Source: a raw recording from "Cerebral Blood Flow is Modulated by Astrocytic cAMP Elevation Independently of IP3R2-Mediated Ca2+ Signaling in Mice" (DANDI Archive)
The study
The authors ask whether a rise in cAMP in astrocytes, the cells that wrap brain vessels, changes vessel diameter, and whether that needs calcium release through IP3R2. bPAC, a bacterial enzyme that makes cAMP under blue light, was expressed in mouse cortical astrocytes by AAV.

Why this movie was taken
It is one of several recordings of bPAC mice given a 1 s blue-light pulse, in IP3R2 knockouts and wild types. This is an awake male knockout, 15 weeks, somatosensory cortex from above, one-photon macroscope. Left: fluorescence of Pink Flamindo in astrocytes (brighter as cAMP rises); vessels are dark, single cells unresolved. Right: smoothed change from the first 18 s; mid-grey none, white brighter, black dimmer, -12% to +12%. Blood volume, movement and bleaching also alter brightness; neither motion nor bleaching was corrected. Blue light is on at 18.9 to 19.9 s; the even flash then is light leaking into the camera. The clip runs 0 to 119.2 s in 150 frames, about 0.8 s apart, each averaging 4 raw frames (5 per second); it is an excerpt of a 1600-frame recording. No spatial scale is recorded.

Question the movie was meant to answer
In a mouse lacking IP3R2, does the astrocyte cAMP signal or the appearance of the vessels change after the blue-light pulse, and if so when, where and for how long?

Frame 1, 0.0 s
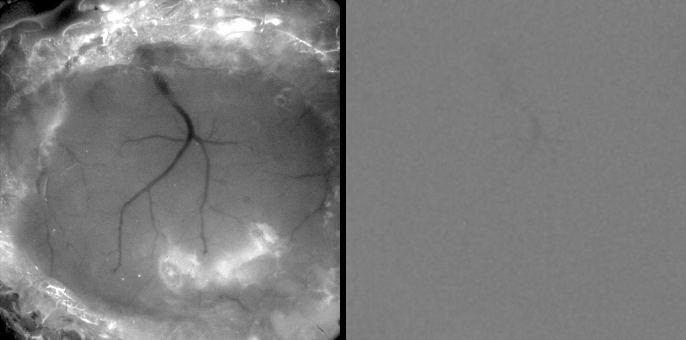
Cortical astrocytes are at rest here, before any blue light. Their endfeet sheathe the brain's vessels, placing them between neurons and the smooth muscle that sets arteriolar diameter. In astrocytes, noradrenaline and other transmitters acting on Gs-coupled receptors normally raise cAMP through adenylyl cyclase, while Gq-coupled receptors release calcium from the endoplasmic reticulum, largely through IP3R2. This knockout lacks that channel, so a blue pulse acting on bPAC should make cAMP directly, testing whether cAMP can act on vessels without IP3R2-dependent calcium release.

Pink Flamindo gives the cortex a diffuse glow summed over many astrocytes and their fine processes. Haemoglobin absorbs that light, so a large surface vessel stands out dark, its trunk splitting into tapering branches; the thick trunk could be a draining vein, but flow direction is not visible. The brightest patches, at the window margin and beyond the distal branches, may be meninges, bone or regrown tissue rather than high cAMP.

The change map is almost uniformly mid-grey, so cAMP sits near its baseline mean. Only the trunk and its branch point are faintly darker, probably from slightly more blood or a small brain shift in this awake mouse, and this precedes stimulation.

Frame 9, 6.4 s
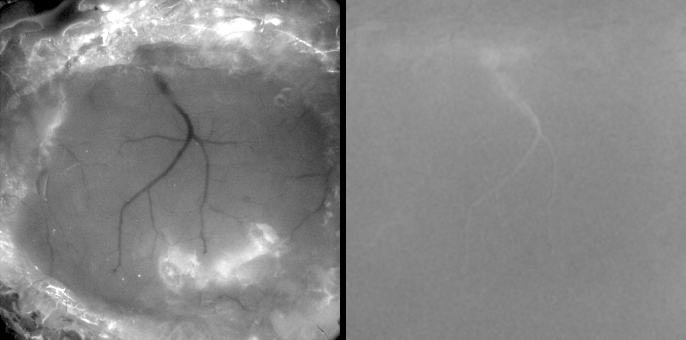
The big surface vessel probably lost some blood abruptly, well before any blue light, so bPAC cannot be the cause. For the first 4 s the trunk only flickered faintly darker, and by 5.6 s it matched its baseline. Within the next 0.8 s the trunk, both long branches and the point where the trunk meets the window margin turned brighter than baseline, as expected if less haemoglobin absorbed the light. The trunk just before its branch point also narrows by about 10%. A change of focus would blur and widen a dark vessel rather than narrow it, so it fits poorly.

An awake mouse can do this by moving or tensing: body movement changes pressure in the chest and skull and quickly shifts blood through thin-walled veins. That is a guess, as the animal's behaviour is not shown, but the brain also slips very slightly sideways relative to the bone in this frame, as movement would cause. The cortex nearest the trunk brightens by about 1.5%, and so does the bone beside it, which holds no sensor-expressing astrocytes. A sudden rise shared with bone is not an astrocyte cAMP signal, which usually builds over seconds.

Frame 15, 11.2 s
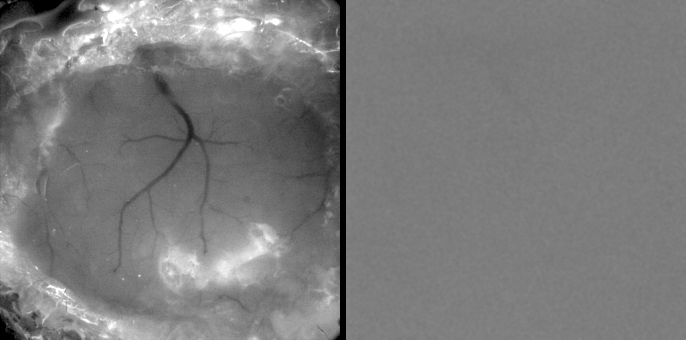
The vessels have returned to their resting state, so the disturbance before the light pulse was brief and reversible. The brightening peaked at about 7.2 s, when it also took in the fine side branches and separate vessels on the far side of the window, and the vessels had lost roughly a sixth of their darkness. It faded at 8.0 s, left only a trace along the trunk at 8.8 s, and was gone by 9.6 s. Because separate vessels changed together without becoming wider or blurred, a cause shared across the cortex is likely, most simply a pressure change that briefly squeezed out blood as the mouse moved. The trunk regained its width as the darkness came back.

The cortex between the vessels rose slightly earlier, already at its highest from 6.4 s near the trunk, and the bone beside it rose and fell with it. Movement, scattered light or less haemoglobin can explain this without any cAMP rise. By 11.2 s there is no sustained Pink Flamindo change. Any response to bPAC will have to outlast or differ in pattern from this spontaneous event of roughly 3 s.

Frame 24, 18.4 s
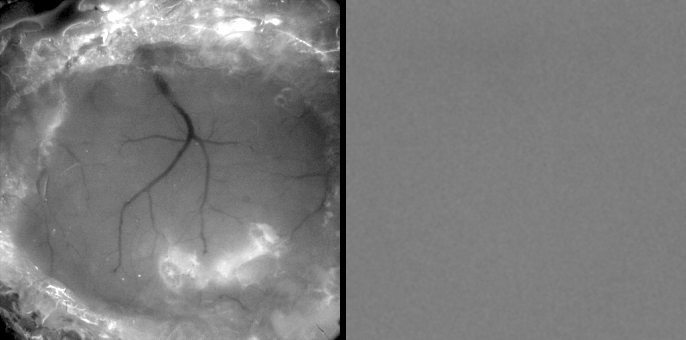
Astrocyte cAMP and vessel filling stay at rest until just before the pulse. For 7 s Pink Flamindo holds near its baseline mean, and the trunk and its branches keep their course and apparent width. The change map shows only faint flicker across the whole field, no larger than frame-to-frame variation, so the earlier vessel brightening neither recurred nor left a delayed cAMP rise. A steady level also means that cAMP production and its breakdown by phosphodiesterases are probably balanced, and that bleaching is too slow to show over this interval.

This quiet stretch is a useful reference, though one spontaneous event in 18 s means another could coincide with the response. In other work, bPAC stays active for some seconds after blue light ends, so cAMP could keep building after a 1 s pulse. A bPAC response should therefore outlast the light leak; a brightness change confined to the pulse would not count.

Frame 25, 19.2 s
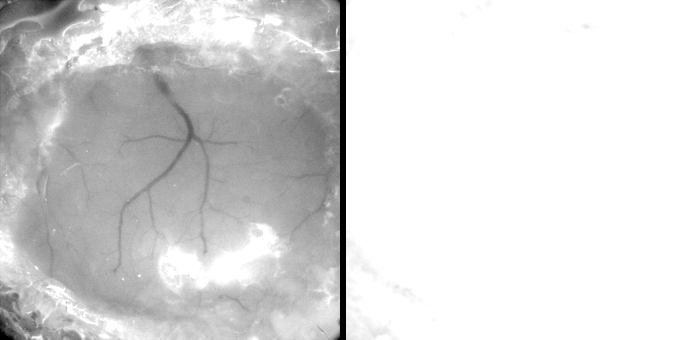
Astrocyte bPAC is now receiving its blue pulse, so cAMP production should be starting, but this frame cannot show it. In bPAC, blue light is absorbed by a flavin, which switches on the attached cyclase to make cAMP from ATP. That needs no Gs receptor and no IP3R2, so the knockout should not block this step. The whole field, including the skull and window margin, jumps past +12% within one frame. That is the light leak, and it hides any early Pink Flamindo change.

The vessels can still be read roughly in the raw view: the trunk and its branches keep their course, and no large diameter change accompanies the pulse. They gain almost the same percentage of leaked light as the cortex beside them, so they look paler in the brighter view without having lost blood.

In other work, blue light alone has dilated surface arterioles, but not veins, in mice without any opsin (PMC5290324), so even a later vessel response would not by itself prove that cAMP caused it.

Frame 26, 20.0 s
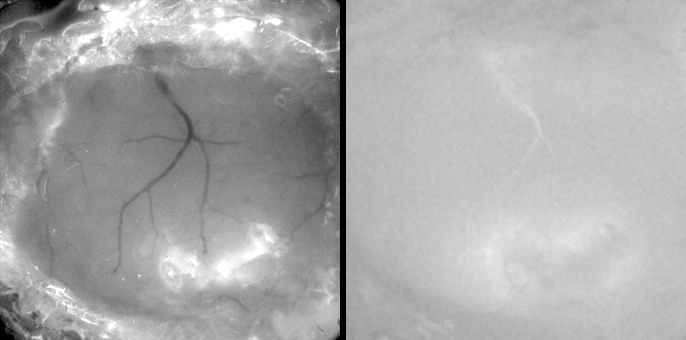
Astrocytes should now be holding the cAMP made during the pulse, with bPAC probably still active, and a first trace may already show. The blue light has nominally just ended and most of the flash has gone, yet even bone is still about 5% above baseline, so a tail of light remains. Cortex is slightly higher at about 6%, and the tissue around the bright patch reaches about 8%, an excess that a shared tail does not explain. Pink Flamindo is built on mApple, and blue light transiently brightened the mApple-based calcium sensor R-GECO1 without any ligand (PMC3586699). Pink Flamindo itself hardly responded to blue light in cells lacking bPAC (PMC5544736), which makes this less of a concern.

The trunk and the start of its two long branches rise slightly more than the cortex, and the trunk before the branch point is about 10% narrower than before the pulse. The brain also slips slightly relative to the bone, as in the spontaneous event. The light pulse or a startle movement could therefore have made this vessel lose blood; it is too early to say that cAMP constricted it. Whatever persists over the next seconds, especially in cortex but not bone, will be more telling.

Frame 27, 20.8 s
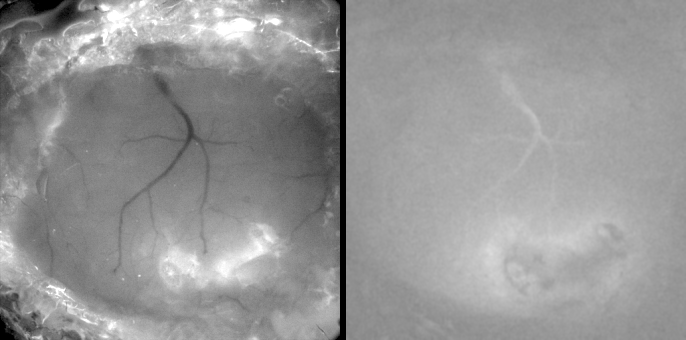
Blood content in the surface vessel has probably fallen about 2 s after the pulse began. As the overall lift drops by roughly half, the trunk and long branches stand out more clearly above the cortex, and the short side branches now join them; the vessels have lost about a tenth of their darkness. A fading light leak should lose this pattern rather than strengthen it. The trunk before the branch point is still about 8% narrower than before the pulse, while the other vessels keep nearly their full width. Constriction of that segment would fit, but the spontaneous event narrowed it as much, and the brain is still slightly displaced, so a movement-driven loss of blood remains possible.

The cortex now stays brighter than the bone and window margin by nearly 2%, and by about 4% around the bright tissue patch. The patch's core rises by 4%, about as much as ordinary cortex. This is what a cAMP rise in sensor-expressing astrocytes would look like, perhaps strongest where expression or blue light was highest. Light-induced brightening of the sensor, or less blood in the cortex, could look the same; persistence will help separate them.

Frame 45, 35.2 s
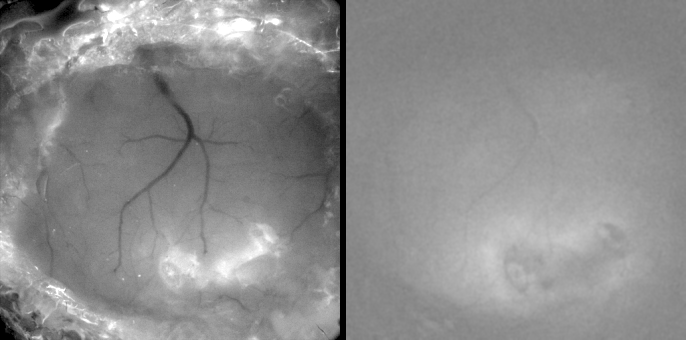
Astrocytes probably hold raised cAMP: about 15 s after the pulse the cortex is still brighter than the surrounding bone, most strongly around the bright tissue patch. There the excess over bone climbed to about 5% by 23 s, stayed level until about 30 s and has just begun to shrink. The bone has settled much closer to baseline, so a light leak no longer explains this. Nor does photoactivation resemble it: in R-GECO1, another sensor built on mApple, it relaxes within about a second (PMC3586699). A blood-volume change in the tissue is not excluded. Continued bPAC activity and slow cAMP breakdown by phosphodiesterases could sustain the signal, and neither should need IP3R2.

The vessels do not share this steady course. Their brightening had mostly gone by 23.2 s, crept back at 28.8 to 30.4 s, was strong at 32.8 to 33.6 s and then reversed, leaving the trunk and long branches slightly darker than the cortex. The trunk before the branch point behaved differently: it stayed about 5% narrower until about 32 s and has nearly regained its width now. This could be a mild, local constriction, since its neighbours did not narrow as much, but the brain also lay slightly off its earlier position, and one recording cannot tie it to cAMP.

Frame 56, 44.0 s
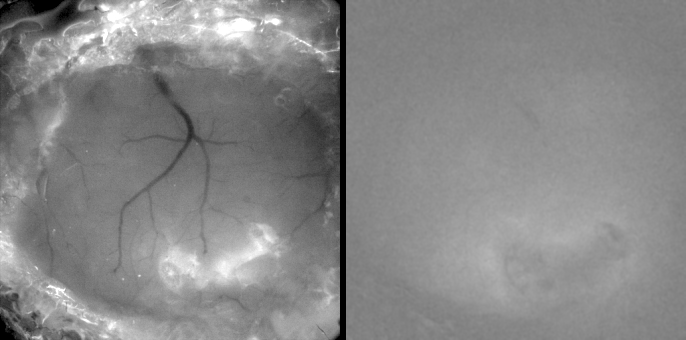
Astrocyte cAMP is probably falling: the Pink Flamindo rise in the cortex has shrunk gradually since about 33 s, and by 44.0 s a little over half of the peak excess over bone remains, still strongest around the bright tissue patch. In neurons, the response to a brief bPAC flash halves in about 10 s (PMC8522238), so slowing bPAC activity and phosphodiesterases clearing cAMP could give such a decline, without IP3R2. The patch core is falling too and remains about 2% above baseline, less than its edge, perhaps because fluorescence unrelated to cAMP dilutes the change there.

Returning tissue blood could give a similar decline, and bleaching may add to it.

The vessels do not follow this decay. The trunk and branches switch from darker to faintly brighter at 38.4 to 39.2 s, darker again at 40.8 s and faintly brighter at 43.2 s, and at 44.0 s only a short dark segment stands out in the trunk before the branch point. That segment is now about 3 to 5% wider than before the pulse, while the branches keep their width. Its two edges have moved slightly apart, so the start of a local widening fits better than a small shift.

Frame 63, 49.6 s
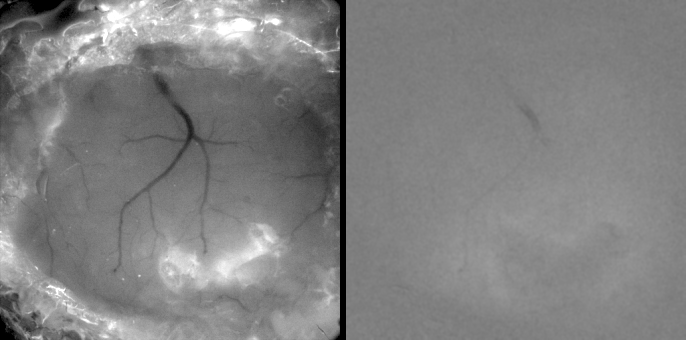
Astrocyte cAMP is probably well on its way back to rest about 30 s after the pulse. The Pink Flamindo excess over bone keeps shrinking, and by 49.6 s roughly a third of its peak remains, most visible around the bright tissue patch. It passed half its peak at about 46 s. Phosphodiesterases clearing cAMP after bPAC shuts off would fit. Part of the loss may instead be blood: the cortex dims slightly as the vessels darken at 45.6 and 49.6 s, so the last step down is not a clean cAMP measure.

The vessels still fluctuate. Both long branches darken at 45.6 s, brighten slightly at 48.0 to 48.8 s, and one darkens faintly again at 49.6 s. The trunk segment before the branch point does something slower: it has darkened steadily and is now 6 to 9% wider than before the pulse, with its two edges moving apart. More blood in a locally dilated segment explains this better than a brain shift, which would move both edges the same way. The branches and the trunk near the window margin do not widen. Slow, local swings of this kind are typical of muscular arterial walls and weak in veins (PMC12361817), so an artery in or over the trunk may be responsible.

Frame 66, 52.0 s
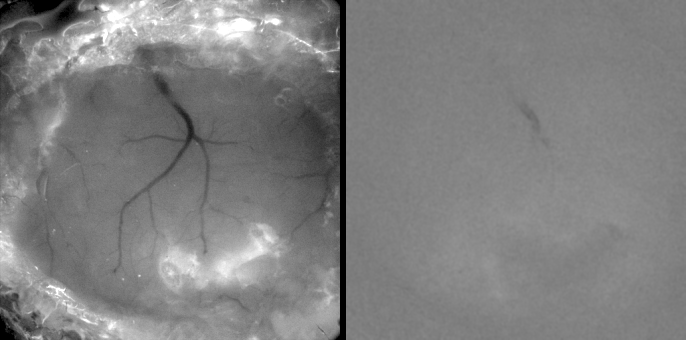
Astrocyte cAMP probably stays slightly raised, about 33 s after the pulse. The Pink Flamindo excess over bone is down to roughly a quarter of its peak, small over most of the cortex and most visible along the edge of the bright tissue patch. That edge has marked the strongest rise since 20.8 s, so the last signal is fading in place rather than spreading to other astrocytes. Slow phosphodiesterase clearance would fit, but the change in these 2.4 s is little more than flicker, and bleaching could hide a small residue.

The long branch that had darkened at 49.6 s is back to neutral by 50.4 s, another brief swing. The trunk segment stays darker down to the branch point and is now about 9 to 11% wider than before the pulse, while the branches it joins keep their width. A local dilation that lets more blood into this stretch explains both changes better than a shift of the brain or focus, because its opposite edges have moved apart and the vessels beside it stay sharp and in place.

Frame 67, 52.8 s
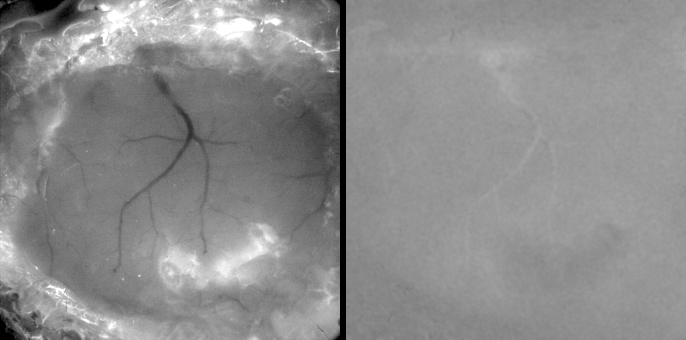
The surface vessels probably lost blood abruptly again, about 34 s after the pulse. Within 0.8 s the two long branches, a fine side branch and the trunk near the window margin turn brighter than the cortex, much as they did at 6.4 s before any blue light, and the brain again slips slightly relative to the bone. That resemblance favours a recurring body movement or pressure change over a delayed bPAC effect.

The cortex brightens by about 2% in the same step, and so does much of the bone, with the core of the bright tissue patch rising about as much as its edge. This is therefore not evidence of a second astrocyte cAMP rise: cAMP had been declining over many seconds, and a jump shared with bone points to movement, scattered light or less haemoglobin.

The darker trunk segment almost disappears, leaving a thin dark line. It narrows by about a tenth in this one step, back to roughly its width before the pulse, and the other vessels narrow slightly. A pressure change that empties the whole surface network would reach a dilated segment too.

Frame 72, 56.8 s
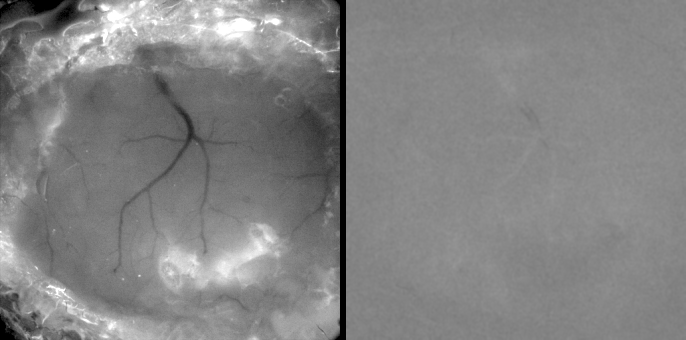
The vessels are returning to rest after a second brief loss of blood that lasted roughly 4 s. The brightening peaked at about 53.6 to 54.4 s, when the short side branches joined the trunk and long branches, and the longer branch narrowed by about 6%. It weakened at 55.2 to 56.0 s and is only a trace by 56.8 s. This course closely matches the event before the pulse, so a recurring pressure change or body movement is likelier than delayed, cAMP-driven constriction.

The cortex and the bone brightened and fell with the vessels, which argues against a second astrocyte cAMP rise. The cortex is still slightly above bone, by about 1%, so a small remainder of the first rise may persist.

Thin dark streaks reappear in the trunk just before the branch point from 56.0 s. They run along both sides of the segment, which is again 5 to 9% wider than before the pulse, so its edges lie where cortex showed before. The event therefore interrupted the slow widening of this segment rather than ending it. Such a change on both edges is a dilation, not a sideways shift.

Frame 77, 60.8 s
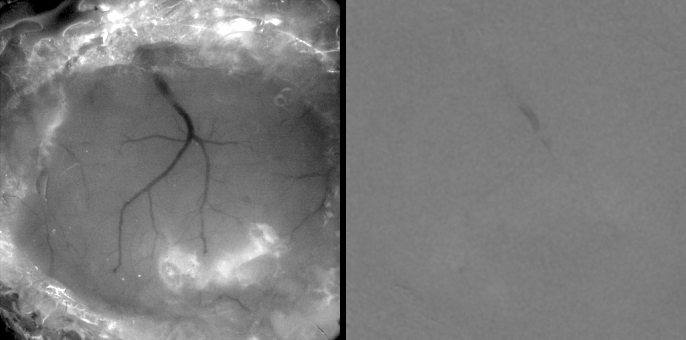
Astrocyte cAMP is probably back near rest about 41 s after the pulse. The last vessel brightening is gone by 57.6 s, and the cortex then drifts down by a flicker-sized amount to roughly its pre-pulse level, with less than a tenth of the peak excess left around the bright tissue patch. The second loss of blood therefore left no lasting Pink Flamindo change, just like the first. Slow bleaching could hide a small cAMP remainder.

Only the trunk keeps a change. As the event clears, the thin streaks fill into one darker segment that holds from 57.6 s, with a weaker spot just beyond the branch point. This segment is at its widest at about 59 s, roughly 10% wider than before the pulse and up to 14% in its widest part, and it has begun to narrow by 60.8 s. The trunk near the window margin and the branches keep their width. A slow local dilation that holds more blood therefore fits best. It peaks when astrocyte cAMP is almost back at rest, so if the two are linked, the link is delayed; spontaneous vessel tone is an equally good guess.

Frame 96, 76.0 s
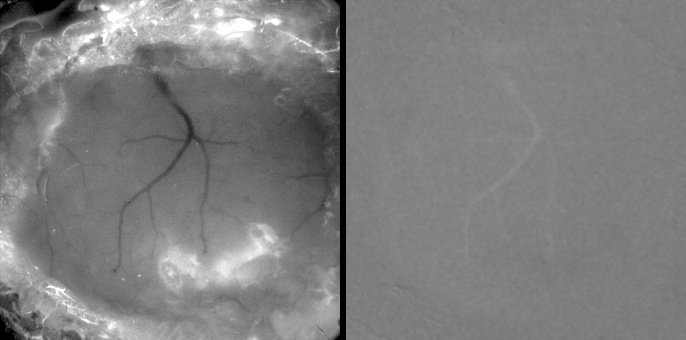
The surface vessels have probably lost some blood again, about 57 s after the pulse. They were quiet up to 75.2 s; at 76.0 s the trunk, both long branches and, faintly, the side branches are brighter than the cortex. This is the same vessel pattern as at 6.4 and 52.8 s but weaker, and no vessel narrows, so a brief pressure change or body movement remains likelier than cAMP-driven constriction.

The darker trunk segment faded from about 62 s and was almost gone by 68.8 s, as its width returned to within about 2% of that before the pulse. The whole swing, from first widening to recovery, took about 25 s, a speed that suits slow changes in vessel-wall tone rather than movement.

Astrocyte cAMP shows no second rise. The cortex drifted slightly down by 73.6 s and the bone drifted with it, so bleaching or illumination explains this better than a cAMP change; the small lift at 76.0 s comes with the vessels.

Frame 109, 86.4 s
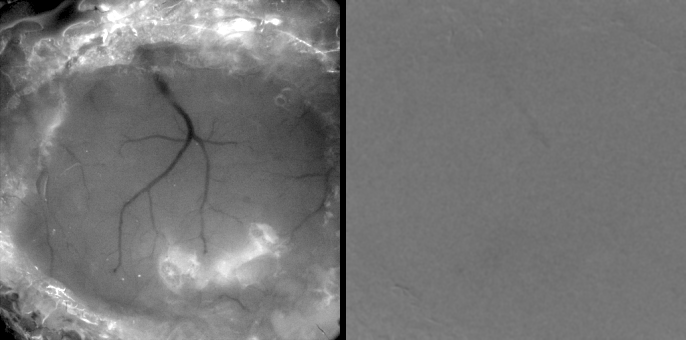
The surface vessels have gone through two brief losses of blood and are back near rest about 67 s after the pulse. The first was almost over by 76.8 s. A stronger one from 80.0 to 82.4 s took in the trunk, its branches, the window margin and separate fine vessels, faded by 83.2 s and was over by 84.0 s. The trunk before the branch point narrowed by about a tenth at 80.8 s and had its width back by 82.4 s, while the brain slipped slightly relative to the bone. Such quick recurrence fits bouts of body movement or pressure change better than a lasting cAMP-driven constriction.

A thin dark streak then returns along the trunk to just past the branch point. Unlike the broad dark segment around 50 to 60 s, it comes with no widening, and the brain rests in a very slightly different position, so a small shift explains it better than extra blood.

Astrocyte cAMP shows no second rise. The cortex lifts and falls with the vessels and ends about 1% below baseline, and the bone is equally dim, so bleaching or drifting illumination is enough to explain the level.

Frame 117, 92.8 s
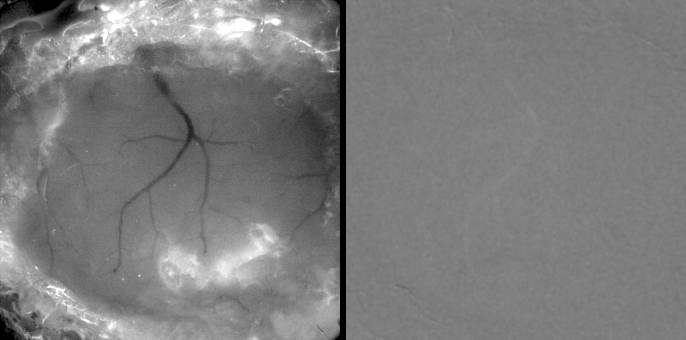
The surface vessel shows only a weak loss of blood or a small movement, about 73 s after the pulse. It stays close to rest until 90.4 s. At 92.0 s the longer of the two main branches turns faintly brighter than the cortex, and by 92.8 s the trunk near the branch point has joined it. The change is much weaker than at 81.6 s and the other long branch barely shares it, so a slight shift is as likely as a pressure change. The trunk and branches keep their width to within a few per cent.

The thin dark trunk streak lingers faintly until about 88.0 s and is then gone, which suits a small, reversible shift.

Astrocyte cAMP shows no second rise. The cortex flickers around a level about 1% below baseline, as does the bone, and lifts a little with the vessels at 92.8 s. The edge of the bright tissue patch, where the post-pulse rise was strongest, no longer differs from the rest of the cortex, so no cAMP signal persists there.

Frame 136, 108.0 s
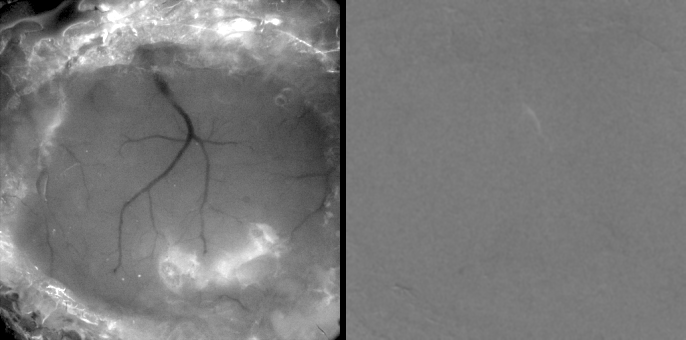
The surface vessels have gone through another brief loss of blood, about 84 s after the pulse. The faint brightening of 92.8 s had nearly vanished by 95.2 s, and weak traces returned along the trunk and longer branch at 97.6 to 100.8 s. By 103.2 to 104.0 s the trunk, its branches, separate fine vessels and the window margin were clearly brighter, having lost up to about a fifth of their darkness, and by 105.6 s most of this was gone. The brain slipped slightly relative to the bone at the same time. Such shared, quickly reversing changes still fit pressure or body movement better than cAMP-driven constriction.

The trunk before the branch point recovers more slowly. It had begun to narrow by about 101 s, was more than a tenth narrower at 103.2 s, and at 108.0 s is still about 7% narrower than before the pulse, leaving a thin bright streak where its edge used to be. This is as much narrowing as followed the blue pulse, yet it comes with no light and no cAMP rise, so the segment evidently narrows and widens on its own.

Astrocyte cAMP shows no second rise: the cortex lifted with the vessels, then returned to slightly below baseline.

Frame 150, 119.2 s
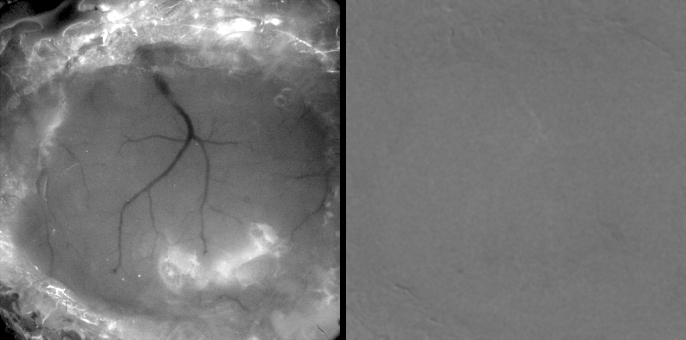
Astrocyte cAMP shows no second rise up to the end of the clip, about 100 s after the pulse. The cortex dims very slightly to just below baseline, and the bone and window margin are at least as dim. A shared cause such as bleaching or drifting illumination therefore explains this better than cAMP falling below rest.

The vessels show only a weak echo of earlier events. At 109.6 s the trunk and longer branch brighten faintly, then fade unevenly. The trunk before the branch point slowly regains its width, to within about 3% by 117 to 119 s, and the thin bright streak along it is barely visible at the end. Fine paired bright and dark edges in the bone point to a small overall shift.

Overall, this knockout shows one slow Pink Flamindo rise, clear from 20.8 s, halved at about 46 s and nearly gone by about 60 s, consistent with bPAC making cAMP without IP3R2. One trunk segment was narrower until about 32 s, wider by about a tenth from 46 to 61 s, and narrower again after 101 s. The last swing had no light to trigger it, so the earlier ones cannot be credited to cAMP, and light effects on vessels and sensor need a bPAC-free control.

